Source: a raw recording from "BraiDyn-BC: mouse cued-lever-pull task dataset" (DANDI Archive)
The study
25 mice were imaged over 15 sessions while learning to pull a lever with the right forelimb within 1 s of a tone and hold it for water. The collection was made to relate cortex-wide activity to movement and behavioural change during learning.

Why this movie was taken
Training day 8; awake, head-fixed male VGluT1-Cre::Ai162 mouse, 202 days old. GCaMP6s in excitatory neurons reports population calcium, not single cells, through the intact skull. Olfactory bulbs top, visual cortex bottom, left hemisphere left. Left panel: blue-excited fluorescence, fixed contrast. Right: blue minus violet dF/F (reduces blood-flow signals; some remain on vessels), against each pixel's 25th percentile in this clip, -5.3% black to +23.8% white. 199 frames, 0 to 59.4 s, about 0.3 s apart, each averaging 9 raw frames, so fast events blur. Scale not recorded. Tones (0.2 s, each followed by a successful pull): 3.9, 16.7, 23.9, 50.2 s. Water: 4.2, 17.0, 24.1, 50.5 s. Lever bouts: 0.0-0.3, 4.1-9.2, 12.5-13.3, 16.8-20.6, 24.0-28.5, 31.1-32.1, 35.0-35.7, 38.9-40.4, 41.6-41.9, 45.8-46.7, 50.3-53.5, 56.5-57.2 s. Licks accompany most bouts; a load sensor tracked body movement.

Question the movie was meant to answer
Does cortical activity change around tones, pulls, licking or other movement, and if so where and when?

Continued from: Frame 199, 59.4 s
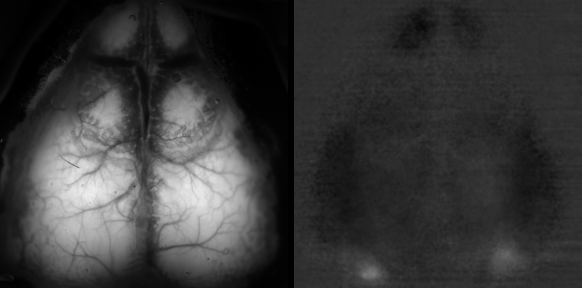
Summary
Motor cortex drives movement, and somatosensory cortex receives touch and posture signals back; GCaMP6s shows their pooled excitatory activity in this mouse. Over the minute, sensorimotor cortex alternated between bilateral recruitment and quiet. Frontal motor, limb and lateral face areas (probably mouth in front, whisker behind) rose together after rewarded pulls (4.8, 17.4, 24.3 s) and during or just after untoned bouts with licking (13.2, 39.3, 46.8, 57.0 s). At 50.4 s frontal cortex led a broader rise.

Frontal activity usually faded first, while limb cortex persisted, often with a left bias (8.1, 20.4, 32.7 s), probably reflecting right-paw contact, movement feedback or posture. The two could separate: frontal and face areas rose with little or no limb activity (31.2, 34.5 s), and limb cortex rose with little frontal or face activity (41.7-42.3 s). Bilateral dips followed or separated events (22.8, 33.6, 36.9, 49.5 s). Posterior, probably visual, foci and the olfactory bulbs varied partly independently; at 59.4 s two posterior foci were active while lateral cortex was suppressed and the bulbs were mildly dark.

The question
Partly answered. Cortical activity clearly changes around movement: sensorimotor areas are strongly active at 24.3, 46.8 and 57.0 s and quiet at 21.9 and 33.6 s, and limb signal tracks the load sensor closely (r about 0.85 in 2 s bins). Untoned bouts recruit similar areas, so neither tone nor water is required. Frontal and face activity at 34.5 s precedes lever movement and lick contact, so preparation or another movement, perhaps whisking, can engage these areas.

Licking is partly separable. Mouth cortex rises with lick contacts, whereas the lick-free bout at 41.6 s drives mainly limb cortex. In this mouse's day-1 resting session, lick-free pulls on average also raised limb cortex (about 12%) more than mouth cortex (about 6%), though they varied. Tone, pull and reward are not resolved: they fall within about 0.3 s of one another, with only four tones, all followed by successful pulls. Missed tones in two other mice do not settle it, because licking or activity already under way often accompanied them. The rise at 50.1 s cannot be dated to before or after its tone. Slow GCaMP6s and residual vessel signal limit timing. One session cannot show learning.

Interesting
1. Frontal and face cortex led limb cortex in two untoned bouts (31.2-32.1, 34.5-36.0 s). In another session of this mouse (day 4), frontal cortex peaked before limb cortex in 7 of 11 untoned bouts and with it in the rest. This could be preparation or facial movement followed by paw feedback; the order is clear, its cause uncertain. Aligning unaveraged frames to paw and face video, then blocking paw sensation, would test it.

2. Limb activity often looked postural. Its focus moved backward and toward the midline in two rewarded bouts (by 5.4 and 18.6 s), the direction from forelimb to hindlimb cortex, and the right side strengthened near bout ends (28.8, around 53.5 s) or matched or exceeded the left in untoned bouts (41.7, 46.8, 57.0 s). Left-paw use or whole-body adjustment is plausible; confidence is moderate. Finer load-sensor traces and video of all paws could separate them.

3. The quiet after 36.6 s reached its low point in visual cortex (36.9-37.5 s) before limb, frontal and face cortex (37.8-38.4 s). Local drops in firing may be involved, but confidence is low: a 25th-percentile baseline guarantees some values below it, the deepest dips reach the display floor, and blood-volume residue remains. Electrical recordings with pupil tracking, and imaging in calcium-insensitive GFP mice, would test this.

